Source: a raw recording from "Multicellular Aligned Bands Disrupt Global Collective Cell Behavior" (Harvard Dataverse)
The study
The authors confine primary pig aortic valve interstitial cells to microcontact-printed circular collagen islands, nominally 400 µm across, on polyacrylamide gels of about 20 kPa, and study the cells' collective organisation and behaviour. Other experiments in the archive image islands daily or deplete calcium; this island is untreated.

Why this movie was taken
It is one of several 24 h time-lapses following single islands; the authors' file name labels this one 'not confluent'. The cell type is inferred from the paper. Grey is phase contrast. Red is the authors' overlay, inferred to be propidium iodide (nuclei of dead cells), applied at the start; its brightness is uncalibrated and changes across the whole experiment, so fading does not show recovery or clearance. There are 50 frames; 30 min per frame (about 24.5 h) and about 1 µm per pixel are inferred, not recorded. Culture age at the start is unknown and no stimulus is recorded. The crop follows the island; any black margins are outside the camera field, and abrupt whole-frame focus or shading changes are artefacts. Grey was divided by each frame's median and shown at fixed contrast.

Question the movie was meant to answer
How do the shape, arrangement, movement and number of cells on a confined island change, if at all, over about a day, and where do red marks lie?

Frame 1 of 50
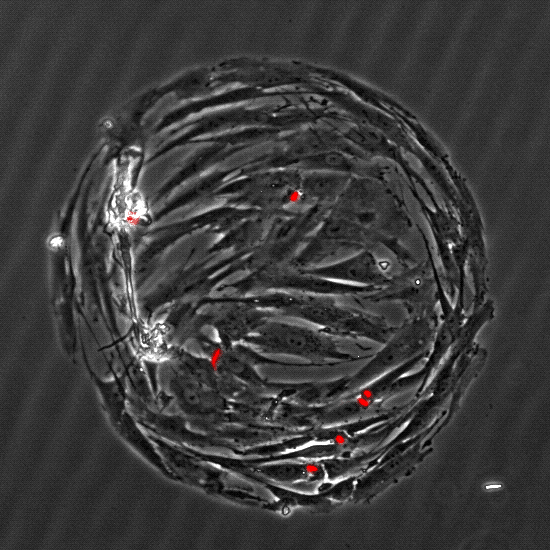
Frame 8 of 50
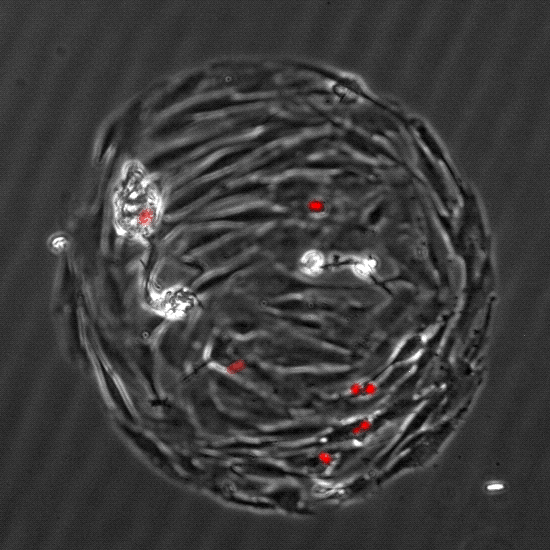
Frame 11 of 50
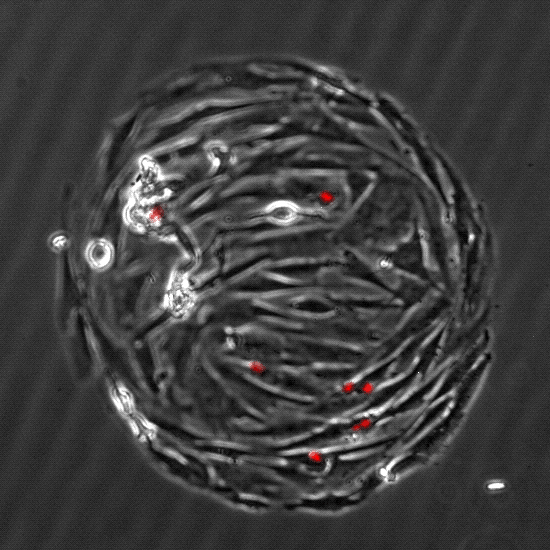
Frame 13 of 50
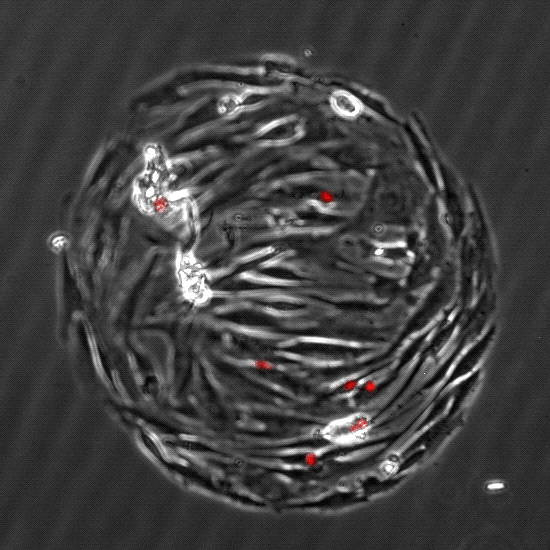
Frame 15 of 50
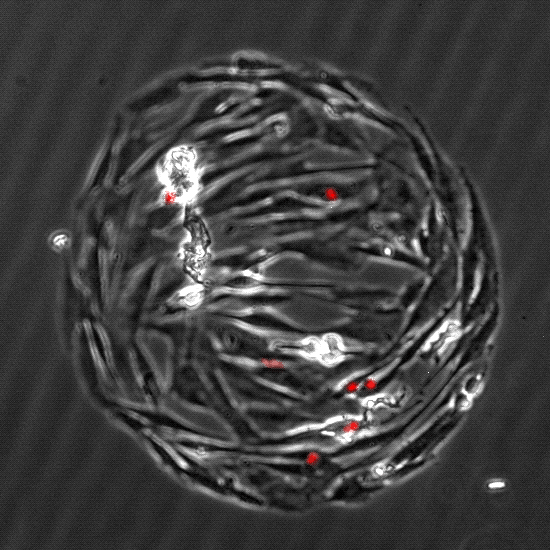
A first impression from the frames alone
Rim cells slide around the disc while the two orientation foci stay in place. The summary reports that rim cells slid about 45° anticlockwise while central cells barely turned. The line joining the two foci also keeps nearly the same direction from frame 1 to frame 50. Cells therefore probably move past the foci, so the pattern is not simply carried with its cells. Paired foci are expected for spindle cells on discs (PMC8767198), but a static defect axis beside a moving rim implies a shear layer and continual realignment of cells near each focus. Something may pin the axis, such as deposited matrix or the interior block.

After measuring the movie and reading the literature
Outer cells slide; cell-pattern axis holds
On a round island of valve cells the outermost ring crept about 30-40 degrees around the disc in a day while the line joining the two points where cell directions converge turned by only a few degrees; the ring's sliding alone would not turn that line, and why the line also lagged behind the slower cells near those points is unknown.

The tests that would settle the cause cannot be run here: there is no nuclear label to follow single cells through the foci, no matrix image and no inhibitor. What follows concerns motion and orientation only.

On this disc, rim cells lie along the edge and the middle cells lie left-right; the fields meet at two +1/2 defects, the only ones in 41 of 50 frames. The line joining them averages 9 degrees, SD 6, and ends about 6 degrees clockwise of where it began. The outermost 20 µm moved anticlockwise in 12 of 12 sectors, by 32-41 degrees depending on how the island is centred. The first reader's contrast is therefore real, with two corrections. Motion falls to 8-20 degrees at the radii where the foci mostly lie, and the foci keep their direction rather than their place: they separate by 60 µm and the left one wanders as its apex cells are rearranged.

Does a sliding rim imply constant realignment at the foci? No. Turning only the outermost ring in real frames by the measured amount moves the axis by 0.1 degree. Cells sliding along their own direction leave the pattern as it was. But I cannot say that nothing is realigned. Carrying frames by the whole measured motion over-rotates the axis in 13 of 14 overlapping starts, 24.5 degrees against 7.5 observed from frame 1. Locally, cells moved 21 and 11 degrees while their foci moved -11 and +4. So cells probably do move relative to the foci by 10-30 degrees, as the reader suspected, though because of motion inside the rim.

In the other three islands the whole combination repeats in none: one turns throughout, one has no resolved rim slip, one turns clockwise. The narrower feature, an interior direction that turns less than its cells, occurs in 4 of 4, with one of them turning part of the way.

Could processing produce this? Crop drift and focus change are small or uncorrelated with the controls. Averaging is a genuine risk: sector means mix cells going both ways, and the tracker has an unexplained inward bias, so the interior lag is less secure than the rim slide; in this island its interval includes zero rotation.

Paired foci in discs are expected, and stationary defects past which myoblasts move, through secreted matrix, are published. What remains new is a confined valve-cell case, with the cause open. The source paper could not be read.

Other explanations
1. Axis held by deposited matrix or another pin (about 20%). For: stationary +1/2 defects depending on secreted matrix are published; director lags cells in 4 of 4 islands. Against: foci wander and separate by 60 px; no matrix image, no perturbation.
2. Inner motion overestimated, pattern simply stationary with its cells (about 20%). For: patch matching showed an implausible inward bias at most angles on all islands, rim gain is 12% too high, innermost bands unresolved, and in this island the interior CI includes zero. Against: zero motion reads zero and the sign reverses in 16-2.
3. Foci carried with local cells (about 3%). For: right focus moved in the cells' sense, +4 deg. Against: 2 of 2 foci lag, one goes the opposite way.
4. Drift, rotation of the dish or focus changes (about 2%): outside speck and controls oppose it.
Elastic equilibrium of a disc nematic accounts for two foci, predicted near 0.67 R, whatever the axis direction; compatible with all of these.

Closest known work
Nearest: PMC10019763, opened by passages: in C2C12 sheets some +1/2 defects are stationary because of secreted matrix while head cells flow to the core and form a second, crossed layer. Same: defects steadier than their cells. Differs: unconfined, no sliding rim; bilayer and matrix shown there, not here.
PMC8767198, opened by passages: reviews Duclos 2017, two +1/2 defects in discs of spindle cells; static theory, no rim motion.
PMC10942803, opened by passages: counterclockwise alignment bias of myoblasts on rings; no slip past defects.
PMC12916785, abstract only: edge flow decoupled from bulk by confinement defects in granular spinners.
PMC6071846 could not be opened.
Left as new: measured rim slip together with a direction-stable defect pair in one confined valve-cell island, and director lag in 4 of 4 islands.

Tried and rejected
Inward flow at the foci: patch matching gave net x of -67 to -96 px on the right and +23 to +54 on the left, but the control ring showed inward motion at most angles on all four islands, not centred on the left focus; no defect-specific flow is claimed. Red nuclei as tracers: few, moving in differing directions, last usable near frame 20. Innermost rotation: unresolved. My first explanation, that no realignment at all is needed, failed the full-profile carry test and was narrowed. Not run: nuclear tracking of individual cells through the foci (no nuclear label), matrix imaging, myosin inhibition.

